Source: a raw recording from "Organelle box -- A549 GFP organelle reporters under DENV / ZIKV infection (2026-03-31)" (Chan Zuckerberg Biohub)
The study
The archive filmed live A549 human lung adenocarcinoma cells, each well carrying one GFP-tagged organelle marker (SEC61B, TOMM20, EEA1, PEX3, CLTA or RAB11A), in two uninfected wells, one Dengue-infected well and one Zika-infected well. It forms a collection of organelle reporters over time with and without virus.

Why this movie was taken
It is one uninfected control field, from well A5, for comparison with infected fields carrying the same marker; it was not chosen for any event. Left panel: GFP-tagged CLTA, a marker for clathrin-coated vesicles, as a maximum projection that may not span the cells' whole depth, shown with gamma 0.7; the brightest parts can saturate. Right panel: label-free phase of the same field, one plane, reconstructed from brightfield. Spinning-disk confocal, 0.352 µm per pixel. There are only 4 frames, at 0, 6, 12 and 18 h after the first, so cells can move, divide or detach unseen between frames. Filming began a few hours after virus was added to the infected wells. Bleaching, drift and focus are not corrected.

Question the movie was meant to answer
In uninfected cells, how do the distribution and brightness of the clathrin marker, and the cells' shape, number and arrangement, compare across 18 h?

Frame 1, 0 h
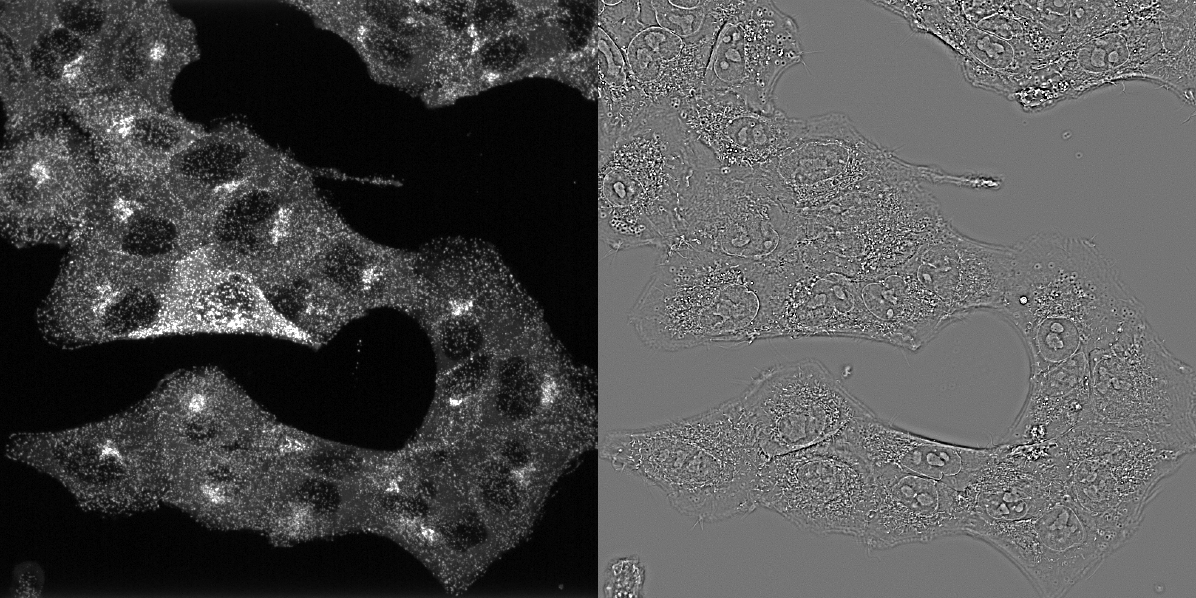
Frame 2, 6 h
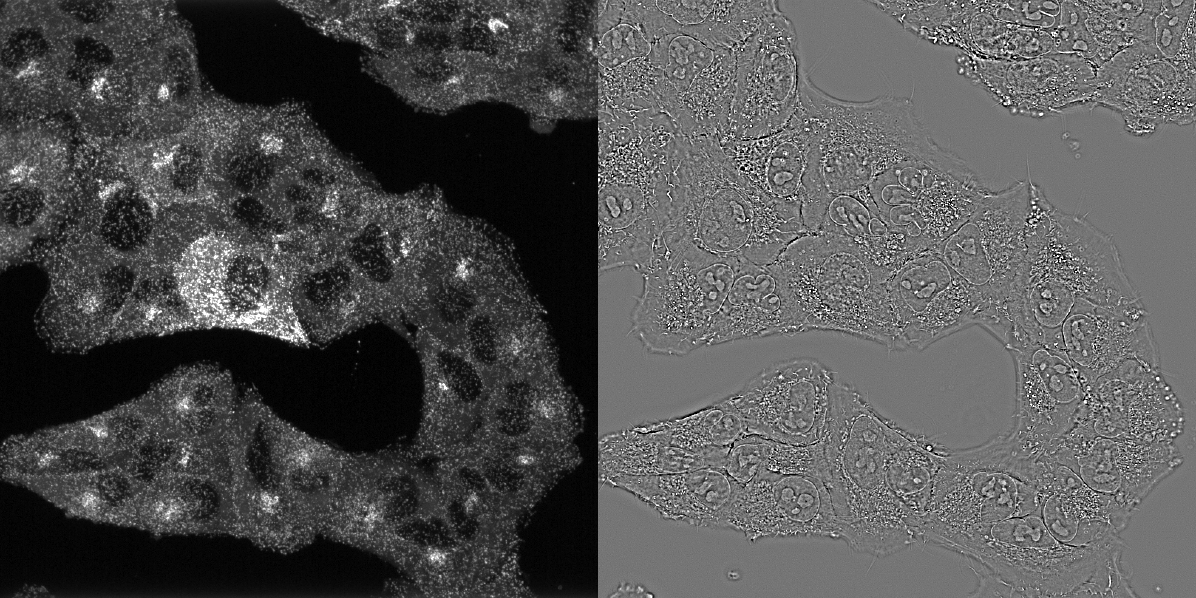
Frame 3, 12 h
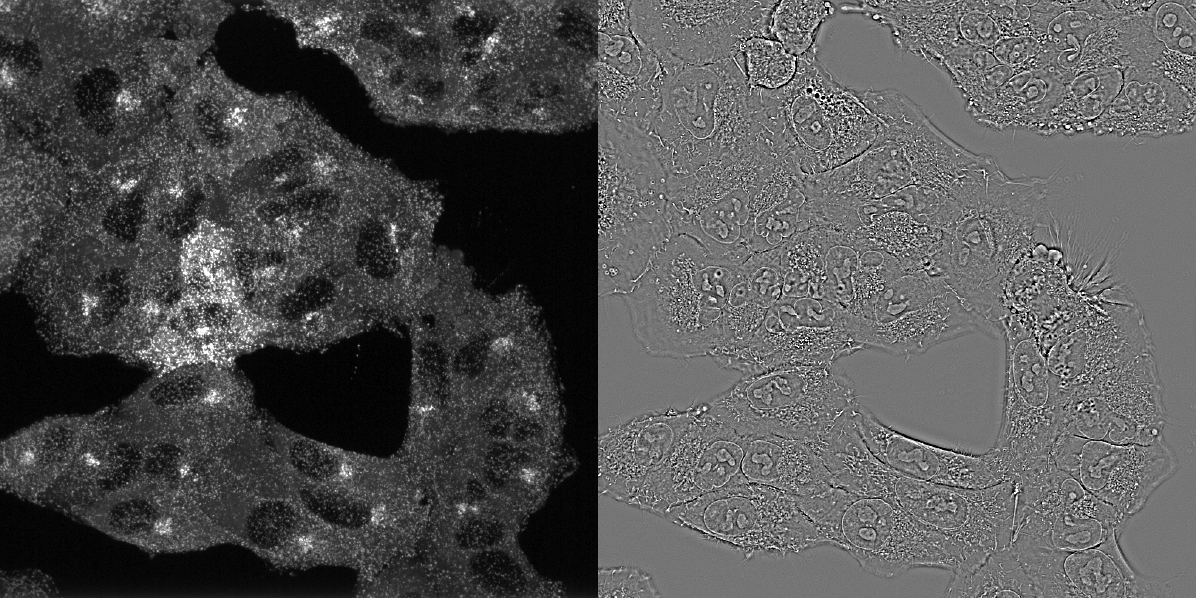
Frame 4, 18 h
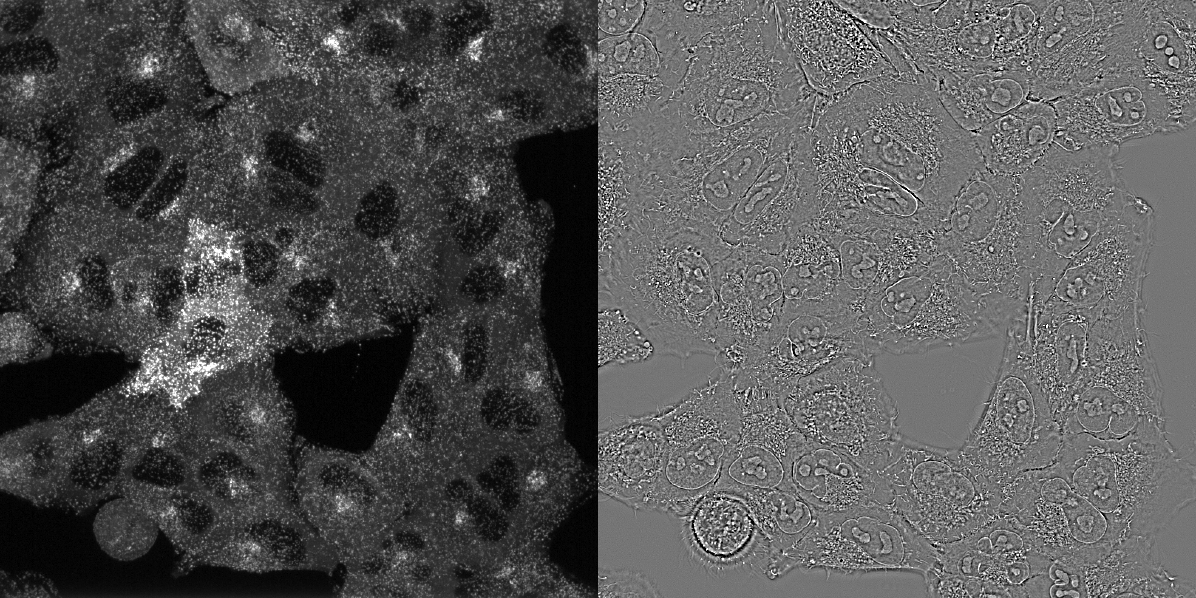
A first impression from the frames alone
A row of CLTA puncta stays on cell-free substrate for 18 h. Frames show a short line of CLTA dots in the same place and the same order at 0, 6, 12 and 18 h, with no visible cell around them. They do not obviously fade, although typical cell signal falls about 13%. Known: coated pits in living cells usually turn over in minutes, and retraction fibres can remain as footprints that in other cells carry little of the clathrin adaptor AP2. Inference: these may be adhesion-linked clathrin lattices or membrane packets that broke off and no longer exchange coat protein. Adsorbed fluorescent debris is the dull alternative. The nearby edge creeps toward the row without covering it, so whether cells reuse or take up this material is untested.

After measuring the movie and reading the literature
Glowing dots stay behind on cell-free surface
In one field of uninfected lung cancer cells, a 16-micrometre row of dots carrying the clathrin-marker signal keeps its place and order on cell-free surface for at least 18 hours while mostly dimming, and is probably, though not provably, membrane left by a cell that pulled away earlier.

What cannot be tested comes first: no membrane, AP2, integrin or untagged control exists, and the row was there before filming. Its origin and make-up are inferred.

When crawling cells pull back they draw out retraction fibres that can snap and stay on the surface. One row of dots in this control field looks like such a leftover, seen through a clathrin label.

The row is real: seven spots over about 16 µm of cell-free surface, of which five keep their order through four of four frames. None of 2000 random layouts gave such a line (P = 0.004 and 0.025 against a clump). It moves with an isolated spot far away to within about 0.15 px, so it is fixed to the specimen and not the camera. Projection hides depth but could not make such a row. Phase shows faint rings at four of seven dots, but also at an isolated particle, so rings prove bodies, not cell origin.

The first reader's 'no fading' fails. D2-D5 together fall to 0.61, at any aperture tried, and cells to 0.83-0.87. Yet one dot stays at 0.91, the sum is flat between 6 and 12 h, and fixed spots in another field hold nearly steady. Fading fits a label that is not renewed, without proving it. The brightest two match a typical punctum at a cell edge.

The nearest thing to a witness is at 12 h, where a cell has withdrawn and left a fan of fibres. Eleven of 14 CLTA spots there lie on phase texture, at the brightness of the dimmer row dots. Against it: six of 14 lie outside the cell's 6 h outline, the fan looks still attached, and cells cover it by 18 h. A bright fibre at 0 h left nothing at four positions still bare at 6 h.

No second persistent row appeared in five other movies; isolated fixed spots occur beyond chance in four of five. These keep debris alive at about 0.25, against about 0.6 for cell-derived residue. A stranded, still-assembled lattice is only one form of residue.

The record has no paper. The nearest opened work describes β5-integrin-anchored membrane tracks lasting days; others describe strings of beads on broken fibres and footprints with hardly any AP2 in another cell type. What is left as new is one case of clathrin-marker signal on a probable footprint; my search was small. Membrane, AP2 and αVβ5 staining with an untagged control would decide it.

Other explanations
1. Fluorescent debris (serum aggregates, dead-cell fragments) lined up by chance, flow or a scratch: about 0.25. For: isolated fixed spots in 4 of 5 other movies; the main field's isolated spot has the same fading (0.59) and its own phase ring (3.9). Against: random placement does not give the row, but that does not exclude debris lined up by a scratch or flow.
2. A true stranded clathrin lattice held by integrin: about 0.12, a subset of the best explanation. For: D1-D2 as bright as cell puncta. Against: soluble GFP-CLTA trapped in a bead would look the same; phase rings suggest a body rather than a flat coat.
3. Thin process still attached to a living cell and exchanging clathrin: about 0.1. Against: fixed positions, no visible connection. The nearest cell touches D1 only at 18 h.
4. Imaging or processing artefact: under 0.02. Rigid stage drift excludes hot pixels and copied frames. Maximum projection cannot create fixed spots in a line, but it hides depth, so 'on the surface' is inferred from immobility. Gamma was inverted before photometry; downsizing (spots about 0.6 px sigma), compression and focus change add flux scatter. Aperture choice does not alter the fading.
Fading could be bleaching without renewal or slow loss; four frames cannot separate them.

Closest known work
Nearest: PMC10431708 (opened, passages): fibroblasts leave β5-integrin-anchored membrane tracks from retraction fibres, stable for days, sometimes pearled; clathrin there belongs to the cancer cells that later grip and engulf them. Same: long-lived surface residue. Differs: cell type, and donor clathrin is not reported in the passages read. Left as new, if the dots are cell-derived: clathrin-marker signal on such residue for 18 h, one case.
PMC11473597 (opened, passages): retractosomes, 50-250 nm beads on a string along broken-off retraction fibres. Same geometry; no clathrin on them in the passages read.
PMC10920918 (opened, passages): αVβ5 retraction fibres break off as footprints and show hardly any AP2 in C2C12; respreading cells reuse the scaffold. Differs: A549, clathrin light chain signal, AP2 unknown.
PMC13522860 (opened, passages): review of clathrin plaques and tubular lattices; passages read do not describe clathrin left after a cell departs.
PMC11081009 (opened, passages): migrasome-like structures long known; no clathrin hit.
PMC2731173, PMC10225744: abstracts only, not opened; plaques and reticular adhesions in cells.

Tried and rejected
Fixed-pattern or hot-pixel artefact: rejected by shared stage drift. Chance alignment: rejected. Thread between dots: none except beside D1. Persistent rows in five other movies: none. Loose-drift persistence search matched spots inside dim cells and crashed; discarded. A detector crash was fixed. The spot at (276,24) has a meaningless 18 h value because cells cover it; the 18 h bare null is spoiled by a cell entering its box, so phase was tested on frames 1-3 only. My earlier statement that fixed spots occur in all five other movies was narrowed to 4 of 5 after a chance test, and the claim that residue was seen being deposited was narrowed to CLTA spots on fibres that still look attached. Cell reuse or uptake: untestable.

